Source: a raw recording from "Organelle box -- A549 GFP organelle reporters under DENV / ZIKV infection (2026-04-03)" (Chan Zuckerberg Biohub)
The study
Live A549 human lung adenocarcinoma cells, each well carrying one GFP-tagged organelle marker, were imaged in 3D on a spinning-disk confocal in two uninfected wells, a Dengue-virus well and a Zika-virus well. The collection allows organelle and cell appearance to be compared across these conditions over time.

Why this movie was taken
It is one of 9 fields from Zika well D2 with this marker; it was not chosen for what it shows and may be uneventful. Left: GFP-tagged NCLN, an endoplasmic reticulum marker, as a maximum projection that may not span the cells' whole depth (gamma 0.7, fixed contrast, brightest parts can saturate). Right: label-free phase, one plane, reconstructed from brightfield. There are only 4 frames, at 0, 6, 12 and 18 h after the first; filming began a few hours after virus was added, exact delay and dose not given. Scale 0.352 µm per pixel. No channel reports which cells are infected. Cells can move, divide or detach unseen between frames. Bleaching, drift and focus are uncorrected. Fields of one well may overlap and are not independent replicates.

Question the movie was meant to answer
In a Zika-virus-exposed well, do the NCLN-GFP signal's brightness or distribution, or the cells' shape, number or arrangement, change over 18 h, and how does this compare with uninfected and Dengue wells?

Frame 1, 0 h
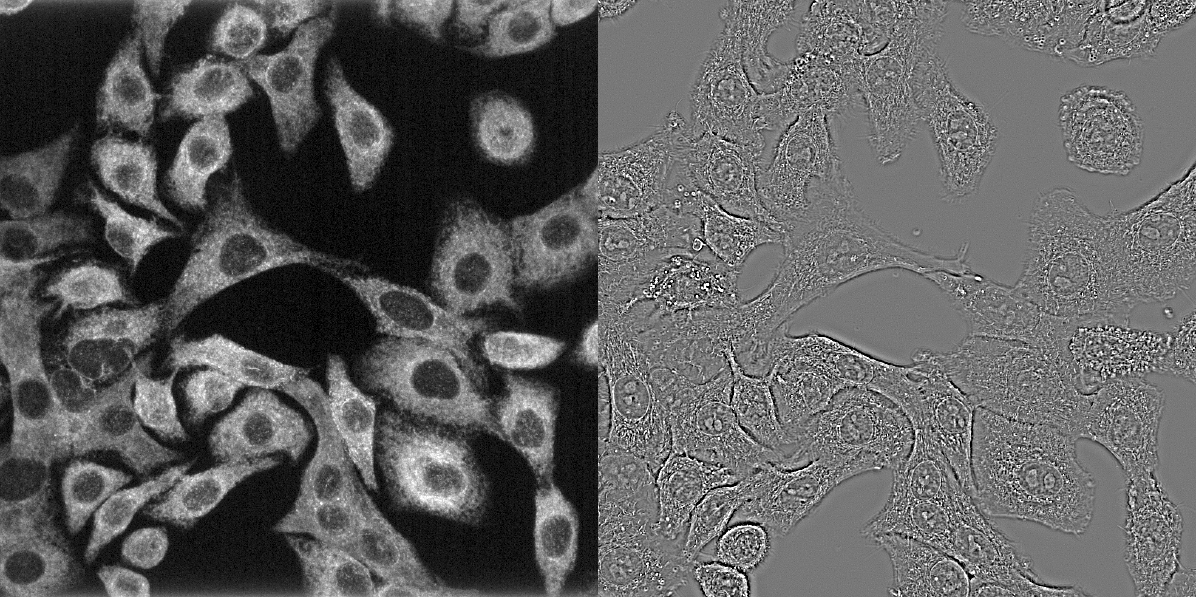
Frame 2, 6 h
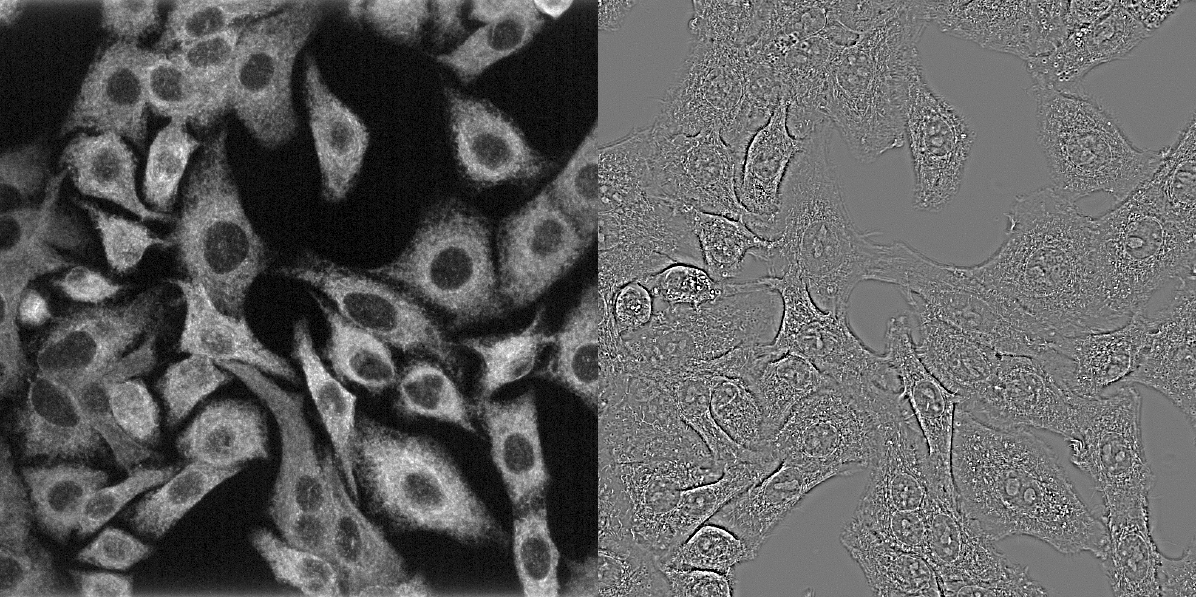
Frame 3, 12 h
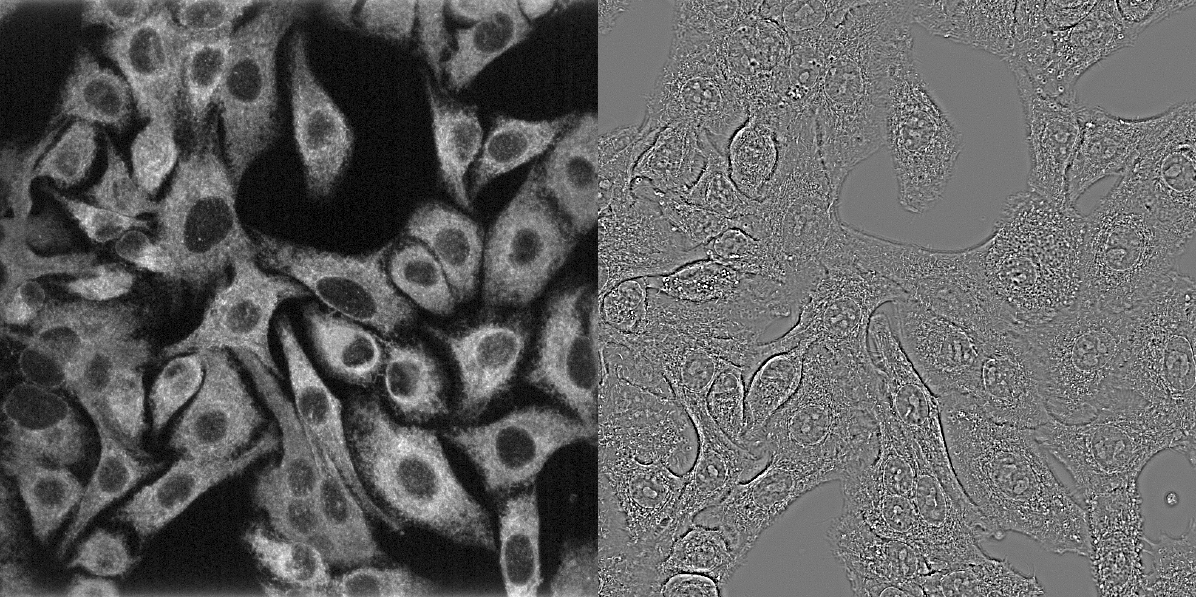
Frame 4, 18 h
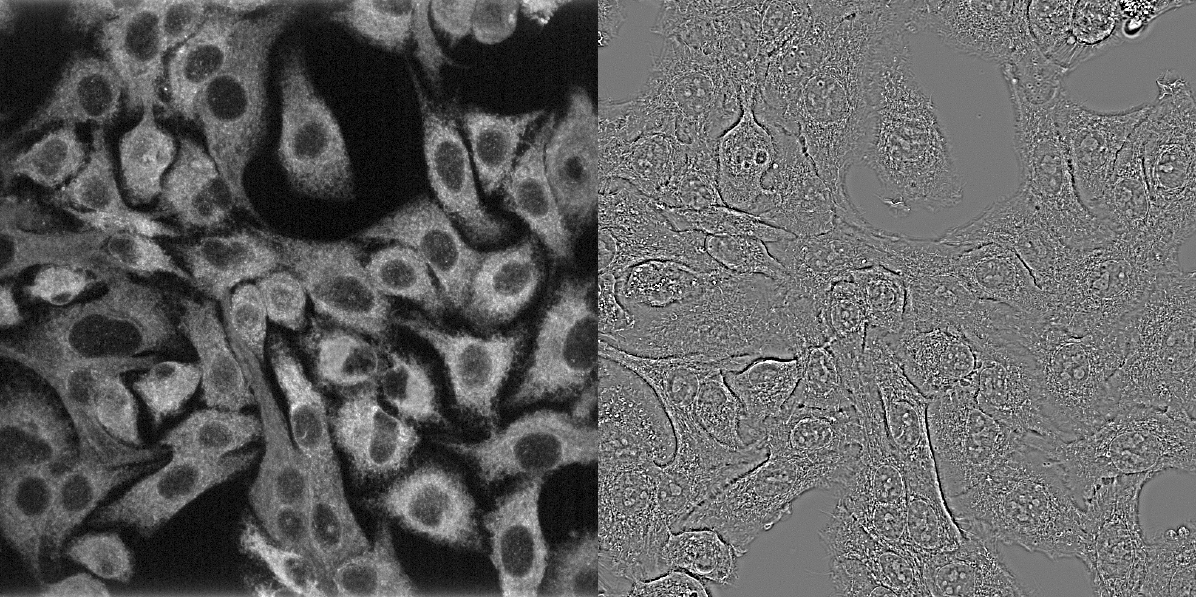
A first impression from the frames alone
ER changes from mesh to a smooth one-sided mass against a notched nucleus. The frames show granular, one-sided NCLN at 6 h, a more even texture at 12 h (clearest in the left cell), and dense, nearly featureless masses beside flattened or notched nuclei in both cells at 18 h. Nearby cells keep a reticular ER under the same imaging. Other work on Zika describes one large ER-containing compartment beside a bean-shaped nucleus, so a maturing viroplasm is a reasonable inference. Loss of texture separates this pair from cells that are merely crowded or have off-centre nuclei. A thick cell in maximum projection could also look smooth, and no marker shows infection.

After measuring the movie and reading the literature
Smooth ER mass forms beside nucleus, virus wells
In two neighbouring cells of a Zika-exposed well, part of the endoplasmic reticulum looked like a smooth mass on one side of the nucleus; similar masses were picked out in all four virus-exposed fields checked and in neither of two uninfected fields, which fits, but does not prove, the known gathering of this organelle for viral replication.

What cannot be tested comes first. Infection was not labelled, and only maximum projections are available, so a viral cause and a solid ER body remain inferences. Projection through a thick cell could itself make ER look smooth.

Flaviviruses replicate on endoplasmic reticulum, and Zika is known to gather it beside the nucleus. Here, two of three adjacent compact cells show a smooth one-sided mass by 18 h. The sequence described is only partly right. Against cytoplasm of equal brightness, the left mass is already smooth at 6 h, smoothest at 12 h, and no smoother at 18 h than at 6 h (median z -1.65, -2.43, -1.63). The right is smooth at 18 h only (-0.93, +0.20, -1.87). The third cell is not smooth (+0.09). The left mass does not brighten.

Much of the appearance is ordinary. One large cell at 0 h is replaced by two small facing cells at 6 h, suggesting an unseen division. Pairs in an uninfected field also carry ER on their far sides, beside flattened nuclei. Nuclear solidity in the pair (0.893, 0.901) lies at the lower edge of eight such uninfected nuclei (0.899-0.940). Position and nuclear shape therefore say little about infection.

Smoothness does separate the fields examined. In a shuffled gallery of equal numbers per field, bounded one-sided masses were scored at 14 of 32 sites from four virus-well fields and 0 of 16 from two uninfected fields; looser scoring gave 18 of 32 and 3 of 16. I had seen eight of the 14 before, so this is only partly blind. Smooth area at 18 h was 3.3-19.5 per thousand cytoplasm pixels against 1.2-1.8. The excess persists where phase contrast suggests rounding, and between two fields of equal cover, ZIKV_4 and uninfected2_4. The main field is the weakest: with another baseline it barely exceeds a control, and it shows no excess in low-contrast areas. There is one well per virus.

I favour a virus-associated ER compartment, about 65% for the left cell and 50% for both, with thickness the main rival. A Dengue field shows it too, so it is not Zika-specific here.

No paper accompanies the record. The nearest opened, PMC8699624, describes one ER compartment beside a bean-shaped nucleus in Zika-infected SNB19 cells; PMC10754076 shows it live in HeLa, and PMC13288479 shows one-sided clustering in A549. What remains new is a live NCLN-GFP example in A549. Single z-slices and dsRNA staining would decide it.

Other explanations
1. Thickness or rounding smoothed by maximum projection. This could produce the look. At 0 h one cell with a 1458-px nucleus occupies the place; at 6 h two compact cells with 874 and 886 px, suggesting an unseen division. Uninfected pairs also have mirrored one-sided ER. Against: six hand-picked ER regions of such pairs, all in one uninfected field, had median z -0.64 to +0.93 and four rounded or compact uninfected cells -1.16 to +1.68 (some ROIs poor). Stratified by phase contrast, a crude proxy for rounding, the 18 h excess stays in the highest stratum (virus 4.1-15.1, uninfected 1.9 and 2.1 per thousand), but in the lowest stratum main has no excess (0.18 against 0.33 and 2.03). True thickness is untested. About 25%.
2. Focus, bleaching or noise. Bleaching adds relative noise, opposite to smoothing; brightness is matched; the third cell stays grainy. Local defocus is untested. About 5%.
3. Density, stress or well effect. Covered area at 18 h is 0.70-0.76 in virus fields, 0.69 in uninfected2_4 and 0.43 in uninfected1_8; ZIKV_4 (0.70) against uninfected2_4 (0.69) still differs 13.9 to 1.2. A well effect cannot be excluded. About 10%.

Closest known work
Nearest opened: PMC8699624 (passages): ZIKV in SNB19 cells; ER becomes one large compartment beside a concave, 'bean-like' nucleus, mature in 23% of infected cells at 12 h and 79% at 24 h; DENV-2 slower, mature at 48 h. Same: location, nuclear description, ZIKV timing. Differs: cell line, mostly fixed and stained, usually toroidal; no toroid resolved here. Its slow DENV course fits poorly with the strong DENV_4 signal here.
PMC10754076 (opened at passages): live SIM of an ER reporter in ZIKV-infected HeLa; clusters converge into dense perinuclear compartments of 50-300 um2 from about 16 hpi, with NS proteins and dsRNA; also DENV. Differs: line, marker, resolution, infection confirmed; the masses there are bright, whereas the left mass here did not brighten.
PMC13288479 (opened at passages): ZIKV and WNV in A549; replication vesicles and calnexin-positive ER cluster on one side of the nucleus. Same: line, asymmetry. Differs: fixed immunofluorescence.
PMC9640912 (opened at passages): live DENV in U2OS; perinuclear ER signal rises over 20 h. Differs: brightness, not texture.
PMC7708840 (abstract only): ZIKV-induced dense tubular matrices in central ER.
PMC13517270 (opened, but the searched terms gave only references; abstract): ZIKV compartment beside the nucleus, formed by remodelled ER.
Left as new: a live A549 example with NCLN-GFP; one search for this marker with flaviviruses found no imaging.

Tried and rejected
Raw CV percentiles barely separated fields because noise depends on brightness; replaced by brightness-matched z. The first baseline used the uninfected fields it judged; refitted to one uninfected field or to 0 h frames. With uninfected1_8 as baseline, main at 18 h is 5.15 against 3.61 in uninfected2_4 (up to 4.30 at 6 h), and each has 4 smooth components, so main alone barely separates. ZIKV_0 is not monotonic. Half-maximum nuclear outlines leaked; watershed is better but imperfect. Some low-z sites are flat dim cytoplasm, so area is not a cell count. The gallery was only partly blind, because I recognised several cells and one person scored it once. My earlier statement that the left cell stays progressively smooth was narrowed after whole-mass measurement.

